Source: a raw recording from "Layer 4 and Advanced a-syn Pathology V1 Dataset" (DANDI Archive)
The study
Alpha-synuclein preformed fibrils, which seed Lewy-like aggregates, were injected into mouse primary visual cortex (V1), and neuronal calcium was imaged there in vivo months later. Files do not say whether this mouse got fibrils or was a control.

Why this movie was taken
It is one of many runs collected to follow layer 4 activity 3-6 months after injection; this one is at 4 months. Live Scnn1a-Cre:GCaMP8s mouse, two-photon imaging. GCaMP8s, mainly in layer 4 excitatory neurons, brightens when they fire; it does not label aggregates. The run is labelled DG, read as drifting gratings; stimulus times are not stored. Left: fluorescence, fixed contrast. Right: same field, dF/F against each pixel's 30th percentile in this clip, 0% (black) to +98% (white); fine speckle is noise, embossed edges are tissue motion. Excerpt of raw frames 171-770 of 1500 (10 Hz), 4 averaged per frame: 150 frames, 0-59.6 s, so fast events are blurred. Frames rigidly aligned and smoothed; bleaching not corrected. Spatial scale not recorded; the picture may be rotated or mirrored.

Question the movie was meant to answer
Which labelled cells change in brightness during the run, when, and are the changes isolated or shared across the field?

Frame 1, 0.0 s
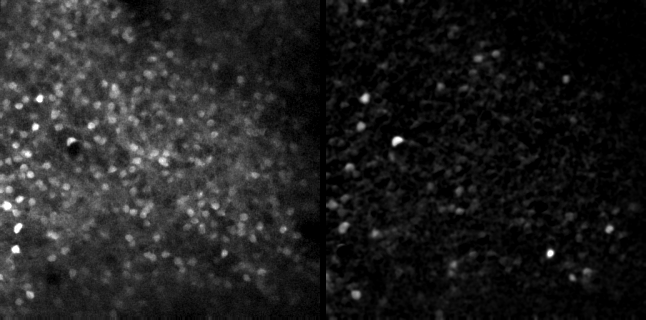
Layer 4 is V1's main thalamic input stage: axons from the visual thalamus excite small, densely packed excitatory neurons, which pass the signal mostly to layer 2/3 while local inhibitory cells restrain them. When a neuron fires, calcium enters through voltage-gated channels and binds GCaMP8s, which brightens, then dims as pumps and buffers clear the calcium. In healthy V1, a drifting grating drives only the cells whose receptive field and tuning match it. Elsewhere, seeded alpha-synuclein has been found to disturb synapses and excitability; this run can show how these neurons fire, but not whether they carry aggregates.

At this moment activity is sparse. Hundreds of labelled somata lie in a hazy neuropil, but only about a dozen scattered cells stand clearly above their own baseline. The strongest is a crescent-shaped soma against a dark round gap, probably a blood vessel in cross-section, and another is an isolated cell on the far side of the field. Neighbours of both stay near baseline, so this is not a shared field-wide event. Several of the brightest somata in raw fluorescence barely register in dF/F, so their brightness is steady, from high expression, high resting calcium or sustained firing. Whether a grating is on now is unknown.

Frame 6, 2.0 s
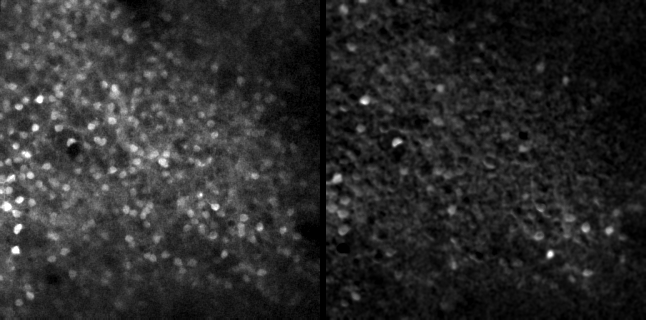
The network moves from sparse, waning activity to a shared rise. Over the first 1.2 s or so, the crescent-shaped soma beside the vessel and several other active cells dim. GCaMP8s is known to clear a brief burst within several hundred milliseconds, so this slower fade probably means their firing tapered rather than stopped at once. The isolated far-side cell dims less and stays bright, so the decline is not uniform.

By 2.0 s, within one averaged frame, the neuropil climbs from just below its usual level to about 14% above it across most of the labelled field. A soma at the near edge and a loose group around the far-side cell also rise, while many somata barely exceed the haze. Neuropil signal pools dendrites, axons and out-of-focus somata, so this suggests many layer 4 cells received common input, perhaps thalamic drive at a grating onset or an arousal change. The dim margin brightens by nearly the same fraction, though this is hard to see, so it is no unlabelled control and probably carries out-of-focus fluorescence. Soma edges look embossed, but the tissue does not shift sideways as the haze rises, so sideways movement is an unlikely cause.

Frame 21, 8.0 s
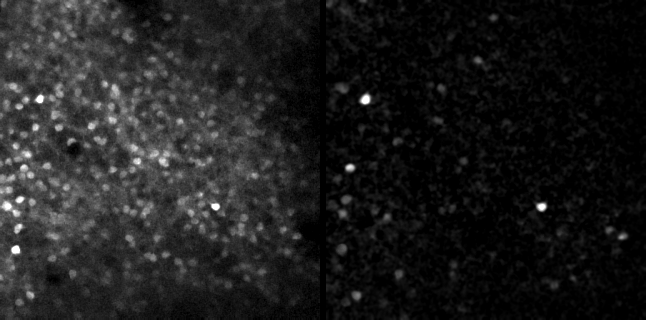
The shared rise peaks near 2.8 s, about 20% above the usual neuropil level, and firing then splits into two patterns. Two separated somata, one beyond the vessel and one deep in the far half of the field, are strong by 3.2 s and still strong at 8.0 s, though the second dips at 4.0 s. A brief GCaMP8s transient should clear sooner, so they probably fired repeatedly; slowed calcium clearance is less likely but not excluded. Other cells take brief turns. A neighbour of the deep cell peaks with the neuropil at 2.8 s and again at 6.4 s. A soma near the field edge does the opposite, firing at 4.0 and 8.0 s as the neuropil falls. A touching pair is bright at 6.0 s and fades by 7.2 s. The crescent-shaped soma stays active until about 6 s, then fades.

The neuropil dips at 4.8 s, returns at 6.0–7.2 s and falls to near baseline by 8.0 s. The later rise shows little embossing, which favours shared input over tissue movement. The two sustained cells outlast it, so their firing does not simply follow the shared drive. The neighbour and the near-edge cell both repeat after about four seconds but out of step, perhaps because they prefer different parts of a stimulus cycle.

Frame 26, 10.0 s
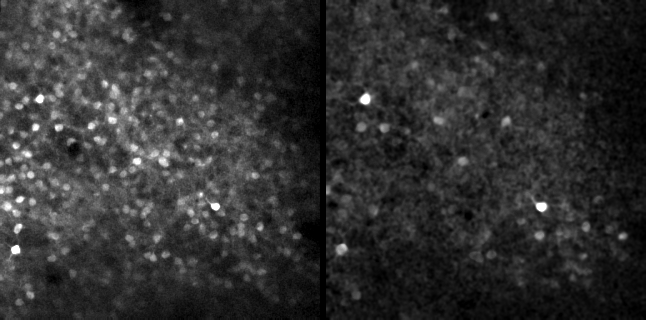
The layer 4 network falls quiet, then enters another shared rise. From 8.4 to 9.2 s the neuropil sits about 4–7% below its usual baseline and the soma near the field edge fades. The cell beyond the vessel stays bright, while the deep far-half cell dims without reaching baseline, so its firing probably slowed.

At 9.6 s the neuropil lifts, and by 10.0 s it is brighter across most of the labelled field. The deep cell jumps with it and a short process, probably a proximal dendrite, lights up beside its soma, as expected if stronger spiking carries calcium into the dendrite. Its neighbour rises for a third time, and two somata near the vessel and several scattered mid-field cells also strengthen, but most barely exceed the haze. The deep cell therefore seems to add shared drive to its own ongoing activity.

The tissue is nearly still sideways here, which favours real activity. Rises near 2, 6 and 10 s hint at a repeating input, perhaps gratings, but three are too few to establish a rhythm.

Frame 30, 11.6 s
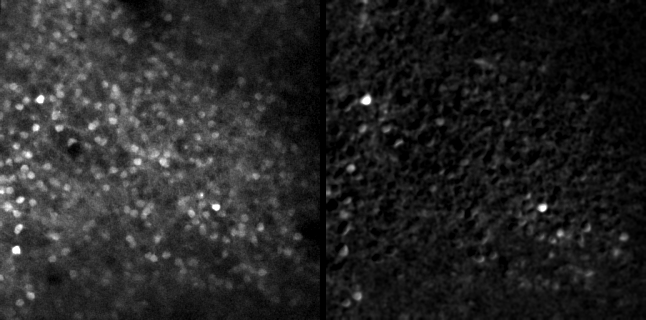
The shared drive drains away over roughly a second, and individual cells leave it at different times. The neuropil stays about 20% raised at 10.4 s, weakens from 10.8 s and is down to about 8% by 11.6 s, not yet at baseline. Tissue movement embosses the last frame and may deepen its dimming, but the decline was already clear at 11.2 s with little embossing, so falling activity is the better explanation.

A near-edge soma fades by 10.8 s, just as the two somata near the vessel peak. Two neighbours of the deep cell also strengthen at 10.4–10.8 s; one is nearly gone by 11.6 s while the other lingers. As they fade, the edge cell that fired at 4 and 8 s brightens again by 11.6 s, so it keeps its spacing while staying out of step with the neuropil. These staggered peaks probably reflect differences in tuning, preferred stimulus phase or local recurrent excitation, which this frame rate cannot separate.

The deep cell weakens and its process fades, consistent with slower spiking and less dendritic calcium, yet its soma remains well above baseline. The cell beyond the vessel barely declines, supporting persistent firing beyond the shared drive.

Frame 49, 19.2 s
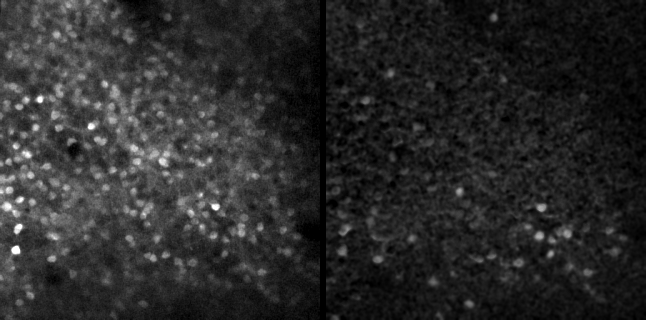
The network reshuffles its active cells: the persistent firing wanes while other neurons take over. At 12.8 s the neuropil sinks slightly below its usual baseline, then from 13.2 s stays raised without another deep dip. The cell beyond the vessel stays strong through the 12.8 s lull, then weakens by 14.0–15.2 s, partly recovers at 16.8–18.0 s and is faint by 19.2 s. Its long firing bout was therefore finite, which argues against fixed calcium overload.

At 14.0 s a mid-field soma and a neighbour of the deep cell flare; the first has halved by 15.2 s, as expected for a brief burst. By 18.0 s the deep cell rebounds and a second neighbour peaks. The first neighbour peaks again at 18.8 s, perhaps reflecting different tuning within one local group.

The pooled signal shows no clear four-second swing here, since it remains 7–14% raised throughout 13.2–19.2 s. Individual cells keep time better: the deep cell's neighbour peaks near 14 and 18.8 s, while the edge cell fires at 12 and 16 s, again about half a cycle away. A cell-specific response to a repeating input, probably gratings, fits this better than one common drive.

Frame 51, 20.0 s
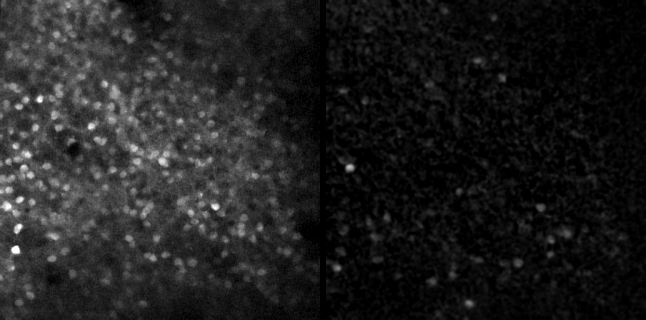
The shared drive collapses and most of the deep far-half group goes quiet with it, while an edge cell that keeps the opposite timing fires. The neuropil falls steadily from about 13% above its usual baseline to about 4% by 20.0 s. The margin falls alongside it, so part of the drop may be optical or focal rather than neuronal.

The group does not dim evenly, which a focus change alone would not readily explain. The brightest neighbour of the deep cell halves by 19.6 s and is almost gone by 20.0 s, as expected if its spiking stopped and GCaMP8s cleared within a few hundred milliseconds. The deep cell and several others dim but stay above baseline, probably because they are still firing weakly or started from more calcium.

Against this decline, the soma near the field edge rises at 19.6 s and is the strongest by 20.0 s. It is the same cell that fired near 4, 8, 12 and 16 s, so this is a repeat of its own cycle rather than an isolated event. It probably prefers a different phase or part of the same repeating stimulus. A cell near another edge also holds its signal.

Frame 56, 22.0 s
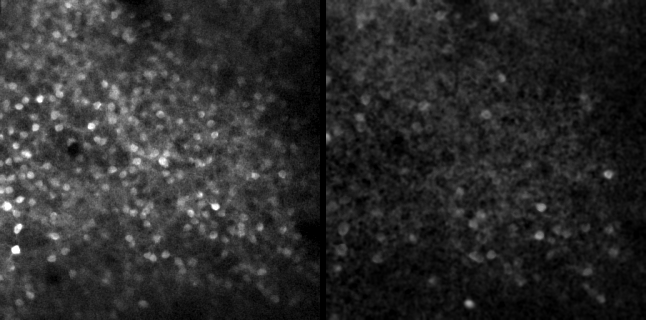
The layer 4 network passes through another lull, then enters a shared rise. At 20.4 s the neuropil drops about 3% below its usual baseline, shallower than the lull near 9 s; by 20.8 s it returns slightly first on the near side, while the far half stays dark. A travelling input could do this, but so could a slight focal tilt. It is weakly raised by 21.2 s and brightest across the labelled field at 22.0 s, about 16% up. The margin brightens as much, probably because out-of-focus fluorescence reaches across the field.

Individual cells follow their own timing. The edge cell that fires in the lulls fades after 20.0 s and is gone by 22.0 s, so its firing was a brief bout. A soma at the near edge and a small mid-field group strengthen at 21.2 s, before the main rise. At 22.0 s a far-side cell switches on within one averaged frame and a neighbour of the deep cell strengthens, probably fresh spiking. The cell near another edge stays bright throughout, suggesting persistent firing.

The timing of this rise and of the edge cell strengthens the case for a four-second input, probably gratings.

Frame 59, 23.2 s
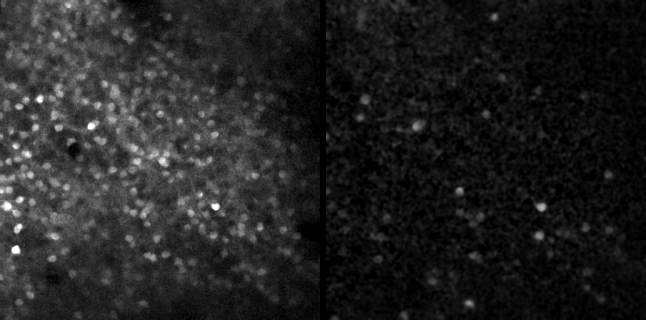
The shared drive drains away again, but several neurons keep firing or fire harder as it goes. The neuropil holds at 11–12% above baseline through 22.4–22.8 s, then halves to about 6% by 23.2 s, so the fall is not yet complete; some of it may be optical, as before.

The far-side cell that switched on at 22.0 s fades to a weak signal by 22.8 s, as expected if it fired only a brief burst. A mid-field soma instead jumps at 22.4 s and holds through 23.2 s, while the deep cell strengthens and its neighbour peaks at 22.8 s and then drops. A soma near the vessel climbs from 22.4 s and is strongest at 23.2 s, when a thin process lights up beside it, probably a dendrite loaded by stronger spiking, though a small focal shift could also reveal it.

These late peaks weaken a simple reading in which cells merely follow the pooled input; recurrent excitation or phase preference within a grating cycle could delay them.

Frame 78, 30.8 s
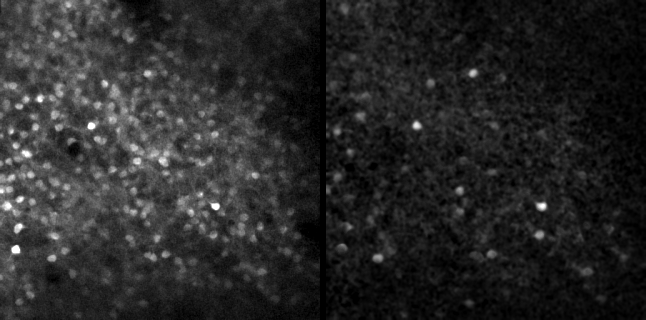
The layer 4 network passes through two lulls with a shared rise between them and ends in another, while a small set of neurons carries activity across the cycles. The neuropil sinks at 24.4 s, climbs to about 14% above baseline at 26.4 s, sinks again near 28.4 s and is clearly raised from 30.0 to 30.8 s. Successive peaks and troughs are both about four seconds apart, which fits the suspected repeating input. The margin follows these swings, so part of each may be optical.

The 26.4 s rise recruits strong cells: the deep cell's neighbour, the soma near the vessel and a soma toward the margin all peak at or just after it. The last two stay active through the second lull, so they probably keep spiking rather than clearing one burst. The neighbour outshines the deep cell at 25.6–27.2 s, but the deep cell leads at 29.6–30.8 s, perhaps reflecting different tuning or changing gratings.

The vessel-side soma is strong at 30.8 s without the process seen at 23.2 s, which weakens the dendritic-loading reading and favours a focal shift.

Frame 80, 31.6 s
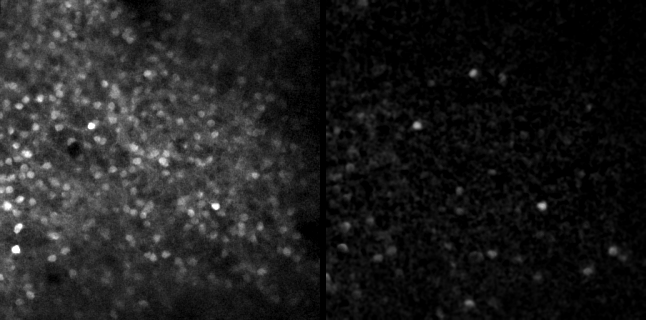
The shared drive drains out of the layer 4 network within 0.8 s, but its neurons do not all go quiet together. The neuropil thins only slightly by 31.2 s, then falls to about 3% above its usual baseline by 31.6 s, lingering a little on the near side. This decline leads into the lull expected near 32.4 s if the four-second input continues, although the margin darkens too, so part may be optical.

A neighbour of the deep cell loses most of its signal by 31.2 s and is nearly gone by 31.6 s, fast enough for GCaMP8s clearing after its spiking stopped. The deep cell, the vessel-side soma and the soma toward the margin dim but stay well above baseline, probably still firing. Against the decline, a soma at the far edge appears at 31.2 s and holds through 31.6 s, and another near a different edge also brightens. The edge cell that fires in the lulls begins to rise again by 31.6 s. A uniform optical dimming cannot produce these opposing changes; cell-specific timing or delayed recurrent excitation could.

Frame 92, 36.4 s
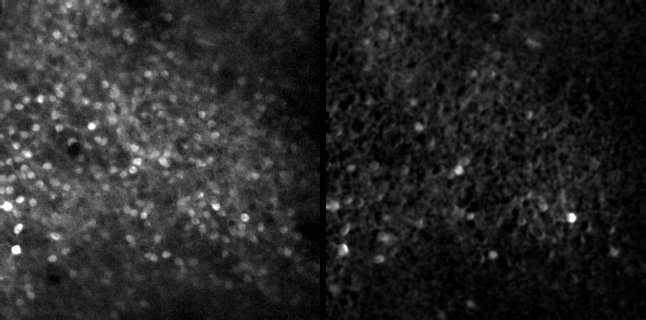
The layer 4 network passes through a lull and another shared rise, then looks active when the suspected rhythm predicts quiet. The neuropil falls about 6% below baseline at 32.4 s, as expected, though the margin darkens too. It recovers by 34.0–34.8 s and thins at 35.2–35.6 s.

The edge cell that fires in the lulls does so again near 32.0 s and 35.6–36.0 s, close to its four-second schedule. A mid-field soma appears during the 32.4 s lull and stays active through 35.6 s, so its firing does not need the pooled input. The soma toward the margin fades from 31.6 to 34.0 s, probably ending its long bout. Another soma in the far half peaks with the shared rise at 34.8 s, then weakens.

At 36.4 s, near the next predicted lull, the neuropil is raised instead. The tissue has just jumped sideways, many somata become dark holes and the deep cell dims to a ring, which points to a movement with a focal component, perhaps from the animal. A bright neighbour of the deep cell and a mid-field pair appear together; they may be firing or may have moved into focus. This frame alone neither supports nor refutes the four-second input, but the edge cell's timing continues to support it.

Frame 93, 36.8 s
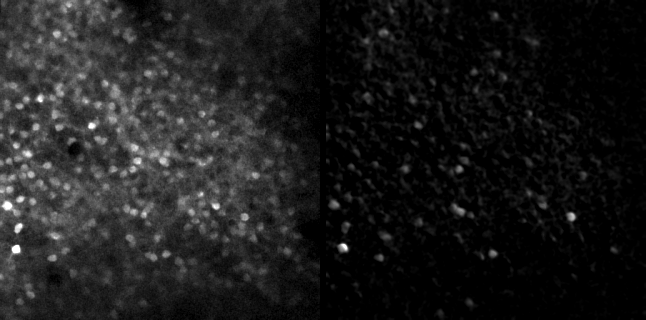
The layer 4 network drops abruptly to quiet, and much of the drop is probably the tissue returning toward its usual plane rather than firing stopping. In one averaged frame the neuropil falls to near baseline while the dark holes at somata disappear. GCaMP8s clearance alone could dim the haze, but would not readily refill those holes. The raised neuropil at 36.4 s was therefore probably partly focal, and the quiet now sits close to the lull expected there, weak support for the four-second input. Slanted soma edges show that the tissue is still displaced.

The bright neighbour of the deep cell and the mid-field pair dim but persist, which favours real calcium signals over cells merely brought into view by the shift. A strong near-edge soma brightens further, probably still firing. A group of touching mid-field somata also strengthens against the general fall; fresh spiking or refocusing could explain it. The deep cell remains weak.

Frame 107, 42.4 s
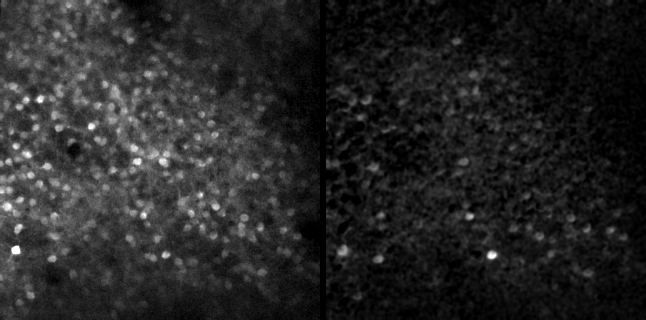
The layer 4 network passes through two more shared rises separated by a deep lull, strengthening the case for a four-second input. The neuropil climbs to about 10% above baseline by 38.8 s, thins at 39.6 s, falls from 40.4 s to 11% below baseline at 41.2 s and is raised again at 42.4 s. The margin swings about as much, so out-of-focus or optical changes probably contribute, but the tissue does not shift sideways between the lull and the 42.4 s rise.

Many separate somata join the 38.8 s rise, led by the deep cell's regular neighbour, which is already active at 37.6 s; most fade by 40.4 s, as expected when spiking stops and GCaMP8s clears. One soma in the far half nearly vanishes in that lull, then becomes the strongest cell at 42.4 s, so its firing probably follows the input. The mid-field pair and the other bright neighbour of the deep cell weaken by 37.6 s. The mid-field soma that came on in the 32.4 s lull stays active through this lull too and strengthens by 41.6 s, before the shared rise, suggesting cell-specific drive. The thin processes visible at 38.8 s may be dendrites filling with calcium or merely shifted into focus.

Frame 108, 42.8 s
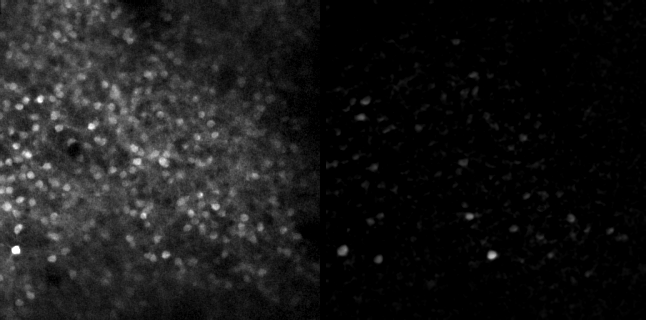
The layer 4 neuropil falls from about 10% above to 3% below baseline within one averaged frame, faster than earlier declines and ahead of the lull a four-second input would place near 44.4 s. GCaMP8s could clear much of a brief signal that quickly, so shared firing may simply have stopped sooner in this cycle. The margin darkens as well, but the tissue does not shift sideways between the two frames, so lateral movement is not the reason; a small change of focus cannot be excluded. The rise itself came on schedule, so the early fall does not argue strongly against a repeating input.

Individual neurons do not follow the collapse equally. The strongest far-half soma loses only about a third of its signal, and two near-edge somata hold much of theirs, probably because they are still spiking. The mid-field soma that outlasted the previous lull weakens but persists, while several other far-half somata almost vanish. Many faint somata now stand out mainly because the haze around them is gone, so they need not be newly active.

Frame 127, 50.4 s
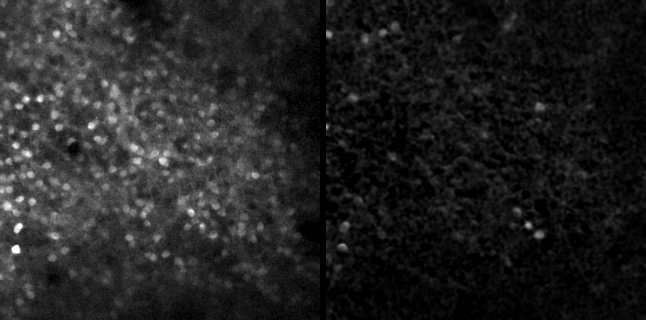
The layer 4 network stays quiet for most of this stretch, then joins a shared rise at 50.4 s. The far-half soma that led at 42.8 s drops out by 44.0 s, so its firing probably stopped. A weak near-side lift then reaches the margin, so it may be optical. From 44.4 to 47.2 s the neuropil stays below baseline, and by 45.2 s almost everything is silent except a near-edge soma, which stays above baseline and is probably still spiking. The lift expected near 46.4 s does not even reach baseline, so this cycle is nearly missing. Tissue movement embosses near-side somata at 48.0 s, and the neuropil sinks again to 11% below baseline at 48.8 s.

At 48.4 s one soma near another edge flares in that lull, suggesting cell-specific drive, although movement may have sharpened its onset; it dims by 50.4 s as nearby somata brighten. Three neighbouring far-half somata, near baseline at 49.2 s, are now active, two of them strongly. One is the regular neighbour of the deep cell, back on its earlier schedule. They may share tuning or local excitation.

The 50.4 s rise fits a four-second input. It includes the margin and leaves dark holes, so a focal shift probably contributes.

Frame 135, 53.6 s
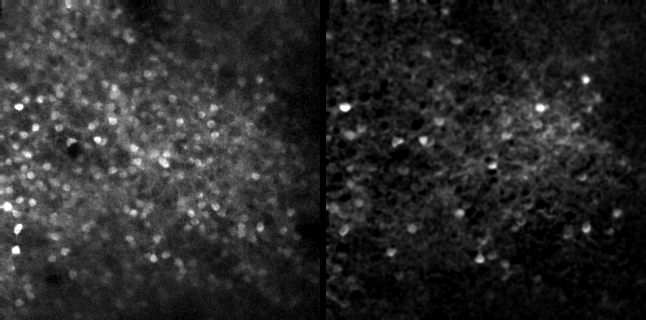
The shared rise peaks near 51.2 s, the layer 4 network drops into a lull, and another shared rise follows. The neuropil thins by 51.6 s, falls about 4% below baseline at 52.0–52.4 s, a shallow lull, and is about 14% above it by 53.6 s. Both lull and rise suit the four-second input. The three far-half somata leave one by one: the middle cell alone is strong at 51.6 s and nearly gone by 52.0 s, as expected when firing stops at different times. On the near side, the edge cell that fires in the lulls flares at 52.0–52.4 s, stronger than for many cycles, and fades as the neuropil returns. It probably prefers another phase of the same input.

By 53.6 s many separate somata are strong. The neuropil is brightest around a far-half soma that was already rising in the lull, perhaps because dendrites and axons of a locally co-driven group overlap there. Inactive somata lose contrast from 51.6 s and dark holes appear, so the focal plane has probably slipped, but this uneven pattern favours genuine activity as a large part of the rise. The crescent-shaped cell beside the vessel also appears at 53.6 s, with an embossed edge, and may only have shifted into view.

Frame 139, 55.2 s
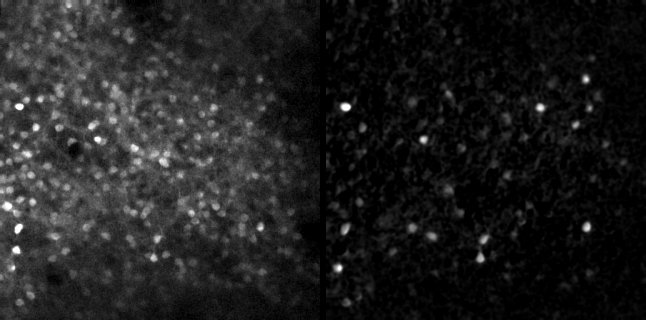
The shared drive drains from the layer 4 network, leaving a sparse set of neurons that probably keep spiking. The neuropil thins gradually from 54.0 to 54.8 s, then falls to about 3% above baseline by 55.2 s, leading into the lull a four-second input would place near 56.4 s. The margin darkens too, so part of the drop may be optical.

A near-edge soma, the far-half soma from the last rise and two cells toward the margin stay strong throughout, too long for one brief burst. A soma just past the vessel, not the one with the long early bout, peaks at 54.0–54.4 s and then weakens. Against the decline, a second near-edge soma and a small group toward the margin strengthen together at 54.8 s. The near-edge soma persists to 55.2 s while part of the group weakens, suggesting late or stimulus-specific drive, though refocusing could contribute to their onset.

The crescent-shaped cell and an embossed mid-field soma lose most of their signal by 54.0 s as the tissue shifts again, so their brightness at 53.6 s was probably largely movement.

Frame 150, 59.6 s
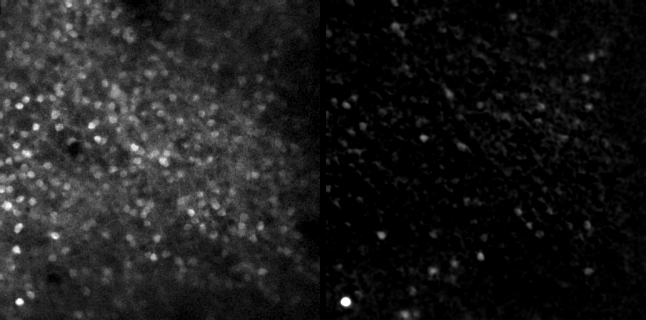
The layer 4 network sinks into the deepest lull of the excerpt, then makes a short shared rise as a different neuron takes over. By 56.8 s the neuropil is far below baseline, reaching about 14% below it at 57.2 s, somewhat later than the lull predicted for 56.4 s. The margin falls nearly as much and inactive somata lose some contrast, so part of this drop is probably optical. Most active somata dim together, so their fading cannot be read as stopped firing alone.

A near-edge soma, strong through the last rise, keeps dimming as the haze recovers, so its bout probably ends. Another near the same edge instead jumps by 58.0 s, peaks around 58.8 s and stays strong at 59.6 s while others fade. That independence favours cell-specific, repeated spiking.

The 58.4–58.8 s rise suits the four-second input, and the deep cell's regular neighbour fires with it, but dark holes at somata show that a focal shift contributes. Over this excerpt, shared swings, cells that repeat at their own phase and long individual bouts coexist; gratings are the likely but unconfirmed cause of the repeats.

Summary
Layer 4 excitatory neurons turn thalamic and local input into spikes. Spiking admits calcium, which brightens GCaMP8s until the calcium is cleared. Over this minute the network combined three kinds of activity. First, the neuropil, which pools many cells' processes, rose and fell together with a period close to 4.0 s. Peaks came near 2.8, 6.8, 10.2, 22, 26.4, 30, 34.4, 38.6, 42.4, 51, 53.6–54.4 and 58.6 s, 10–20% above baseline early on. The rhythm blurred into a plateau at 13–19 s and nearly failed at 46 s.

Second, some somata kept time with that cycle. Over a third of the active cells varied mainly at about 4 s, most peaking with the neuropil. A neighbour of the deep cell fired in nearly every cycle to 38 s and again at 50.4 and 58.8 s. One soma near the field edge fired about half a cycle away, near 4, 8, 12, 16, 20, 24, 32, 36 and 52 s.

Third, a changing set held long bouts. The cell beyond the vessel, already active at 0 s, was strong from 2.8 to about 13 s and waned by 19 s. The deep cell recurred until about 39 s, a far-half soma led at 42.4–42.8 s, and a near-edge soma dominated from 58.0 s.

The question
The movie answers this largely. Changes are both shared and isolated. Field-wide neuropil swings recur throughout, but their size is uncertain: the dim margin swings nearly as much, so it is no unlabelled control. Inactive somata brighten only about half as much as the haze, so one overall light or focus change cannot explain everything. A focal shift from about 51.6 s and a slow dimming exaggerate the later lulls.

Isolated changes are clearer. The crescent-shaped soma stands out at 0.0 s, the deep cell and the vessel-side soma at 30.8 s, a far-half soma at 42.8 s and one near-edge soma at 59.6 s, while most neighbours stay near baseline. The edge cell's firing in the lulls cannot come from uniform brightening. Fast timing, steadily firing cells hidden by the baseline, stimulus identity and any effect of fibrils remain unresolved.

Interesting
The four-second rhythm is very probably stimulus-driven. Another grating-labelled run of this mouse shows it in a similar share of cells, and the neuropil peaks at 4.0 s in two of three other mice, though only one of those has many such cells. In this mouse's spontaneous run, a month earlier, almost no cells follow it, although a weak neuropil component remains. I am confident of the period, less so of the cause until stimulus logs are compared. In layer 2/3 of mouse V1, neuropil responds to gratings more reliably than single cells [PMC5519560].

The edge cell's opposite timing could mean a response to grating offset, or to a different drift phase or direction. Knowing when each grating was on would decide between these.

Some neurons stayed active through several shared lulls, including the cell beyond the vessel and, with dips, the deep cell. This could mean broad tuning, strong recurrent drive or raised excitability. Fibril seeding from the striatum made neurons in somatosensory cortex more active [PMC8643497], but a link here would be a guess. Comparing bout lengths in fibril and control mice, with later aggregate staining of the same cells, would test it.

The deep cell and its neighbours, one of which joined the three adjacent far-half somata at 50.4 s, were active in overlapping, staggered bouts. Tuning in mouse V1 is mostly intermixed, with weak clustering over about 40 µm [PMC4974656], so local co-activity may reflect shared tuning or local excitation. Confidence is low, since neuropil contamination could mimic it. Neuropil-corrected correlations against distance, at full frame rate, would help.

